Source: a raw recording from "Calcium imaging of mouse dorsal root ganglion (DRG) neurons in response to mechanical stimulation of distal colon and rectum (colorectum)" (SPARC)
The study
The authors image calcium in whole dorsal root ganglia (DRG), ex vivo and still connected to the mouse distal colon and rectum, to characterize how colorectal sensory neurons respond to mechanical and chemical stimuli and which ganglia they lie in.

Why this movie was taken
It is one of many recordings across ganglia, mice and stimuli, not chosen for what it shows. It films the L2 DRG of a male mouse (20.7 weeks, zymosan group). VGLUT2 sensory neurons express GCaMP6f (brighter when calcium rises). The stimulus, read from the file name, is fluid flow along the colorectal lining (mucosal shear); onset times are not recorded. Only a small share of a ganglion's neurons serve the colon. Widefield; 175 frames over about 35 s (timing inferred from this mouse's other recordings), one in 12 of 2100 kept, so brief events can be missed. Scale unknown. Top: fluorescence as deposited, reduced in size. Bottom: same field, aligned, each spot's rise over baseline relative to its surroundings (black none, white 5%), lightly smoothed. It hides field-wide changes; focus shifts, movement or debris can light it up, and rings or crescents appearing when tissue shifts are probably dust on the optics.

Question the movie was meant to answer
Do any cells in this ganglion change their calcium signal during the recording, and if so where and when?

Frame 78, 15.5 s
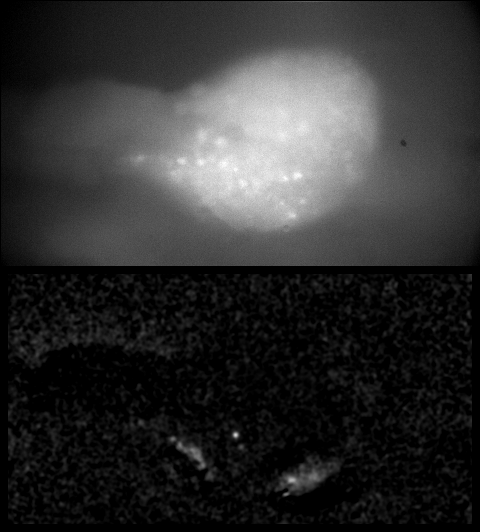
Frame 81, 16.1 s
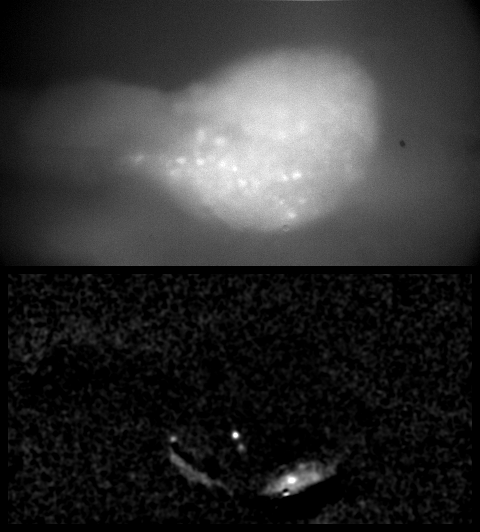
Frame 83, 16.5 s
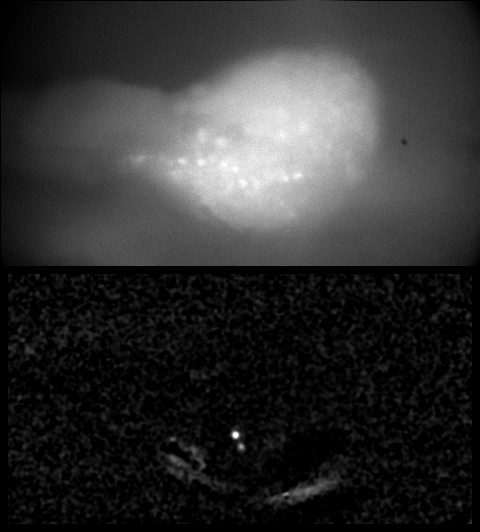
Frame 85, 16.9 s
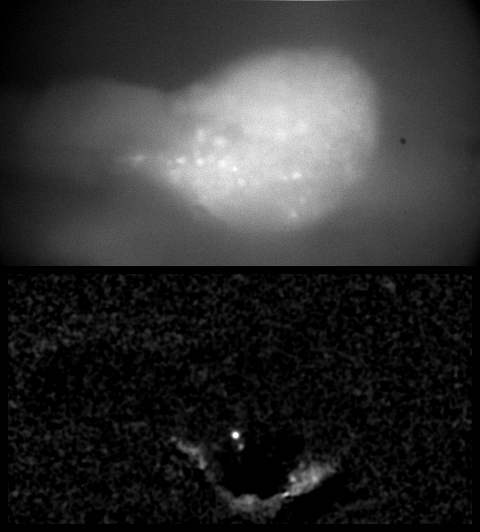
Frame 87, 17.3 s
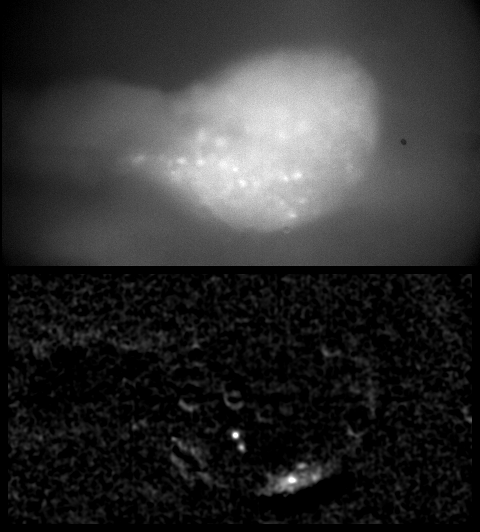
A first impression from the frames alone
One L2 neuron holds a flat calcium plateau for about 19 s, to the end of the recording. Seen: a compact signal is faint at 15.5 s, builds to about 19.5 s, then stays near level to 35.0 s through many focus swings. The first and second responders lose half their signal within about 1 to 2 s once they begin to clear. Inference: sustained spiking is likelier than one load cleared slowly, so this could be a slowly adapting or tonically firing cell beside phasic ones. Sustained firing after irritation is a possible reading, but one cell cannot show it. Caveat: the tissue settles into a lasting new position near 22 to 23 s, and a shifted bright soma can leave a steady false rise beside it. The build-up before that shift argues against this.

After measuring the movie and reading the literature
One neuron-sized spot stays bright during bowel flow
In one film of a mouse sensory ganglion, labelled as fluid flowing along the bowel lining, one neuron-sized spot slowly brightened and stayed bright to the end while two nearby responders faded, but the film cannot show whether it kept firing or just held on to calcium.

One neuron-sized spot of three responders measured in this L2 shear recording stays bright; the other two fade. Causes first: whether it keeps firing, whether it outlasts the flow, and whether irritation matters are all untested, because there is no stimulus clock, no repeat trial in this plane, no unstimulated or saline shear recording and no full-rate trace.

The rise itself is well supported. It begins near 15 s, builds to about 20-22 s and lasts to 35 s, at about 6% in a soma-sized disc. Its width matches the two transient responders, and its local contrast more than doubles, from 4.4 to 10.7%. A bright soma slipping sideways would leave a dark partner; simulations do and the data do not.

Two things tell against the first account. The core clips at the brightness ceiling in a quarter to a half of pixels, and the map is capped, so flatness there means little. My first unclipped trace looked level, but its pixels were picked using the late frames. Chosen by position alone, the unclipped flank slips from about 2.36 to 1.93% between 22 and 35 s, and a decay time near 60 s fits better than none. 'Nearly level' is right; 'flat' is not.

Focus is the strongest optical rival. The rise starts as the tissue is disturbed, and surrounding texture alone explains 73% of the trace. Yet the step survives that correction, and the spot stays raised in all ten later frames that best match rest.

The cell is silent in the one distension movie of the same plane, while responder A reaches 15%. That makes it provisionally mucosal by the group's rules, from one movie each. Two other movies of this ganglion show a different plane and cannot test it. In other mice, one of two shear movies has a weak, partly clipped late rise.

Continued firing and slow calcium handling are about equally likely. Slow build-up suits firing. No ripple, a slight decline and the paper's statement that shear spikes are usually slow enough to resolve speak against it, although 5 Hz sampling and clipping blunt that test. If flow stopped near 30 s, an inference from motion, the decay time afterwards is at least about 12 s.

The source text does not describe such a cell, though its figures were not visible. The nearest paper, PMC6513768, says signals usually return to baseline in 1-2 s. What is left as new is one cell in one trial: a sound observation, a modest lead. Full-rate data and a repeat with logged flow-off would decide it.

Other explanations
1. Focus or depth change (about 12%, raised). For: onset coincides with the 14-15 s disturbance; the ganglion stays dimmer (186 v 195) to the end; the main component of surrounding texture correlates 0.77 with the step, and texture alone explains 73% of the flank trace against 82.5% for the step alone; two bright somata rise 1-2% late, though they clip. Against: adding texture leaves the step (coefficient 1.86 of 2.11); best-matched frames stay raised; blur/sharpening simulations shift it by about 1%; the unclipped neighbours barely change.
2. Sideways shift of the bright soma (about 4%). Simulated shifts to 2 px give at most +4.0% with up to -7.3%, unlike the data.
3. Slow clearance, non-spiking calcium entry or a stressed cell (about 40%). For: no ripple; slight decline; sits by a bright soma. Against: multi-second build-up; the resting contrast was the same in the distension movie (1.055 v 1.054), order uncertain.
4. Continued firing (about 40%), see above.
5. Debris or glia (about 4%): soma-sized and moves with tissue; not excluded.
6. Zymosan effect: untestable with one cell.

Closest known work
Nearest: PMC6513768 (opened in part), same group and method, L5-S1 ganglia, distension and shear. Same: classes, summation above 0.5 Hz, merged elevated signal at 8 Hz electrical stimulation. Differs: fluorescence is said usually to return to baseline in 1-2 s; no long plateau is described in the passages read. Figures unseen.
PMC7991386 (opened in part): source paper, as above.
PMC6288476 (opened in passages): review; mucosal afferents are generally silent at rest and give a brief burst to light stroking. Here the stimulus is continuing flow, so there is no contradiction.
PMC3791392 (opened in passages): maintained calcium discharge in rectal afferent endings during held stretch; differs in site, stimulus and pathway.
Left as new: at most one L2 soma with a many-second, nearly level calcium rise in a shear recording.

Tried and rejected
Run: shift and blur/sharpen simulations, local residual registration, paired-negative search, compact-spot scan, state-matched frames, clipping census, unclipped flank by three pixel selections, decay fits, texture regression, ripple test, contrast change at 169 peaks, 5 other movies. Rejected: pure shift; 'flat' from the capped map or the clipped core; my own late-selected flank as proof of flatness; the 23-26 s dip as biology; clipped bright somata as clean controls; Lyr2 shear as a simultaneous second plane (its motion trace differs).
Processing: the map's cap and the clipped core do make the top look flat, and temporal smoothing softens it; the unsmoothed top panel, aligned independently, still shows the rise and its persistence. Keeping 1 frame in 12 cannot create a 20 s rise but can hide ripple. Whether clipping came from the camera or from preparation is unknown.
Cannot be run here: full-rate trace, flow-off time, repeat trial, no-stimulus control, nerve silencing. Nine searches matched titles and abstracts only.

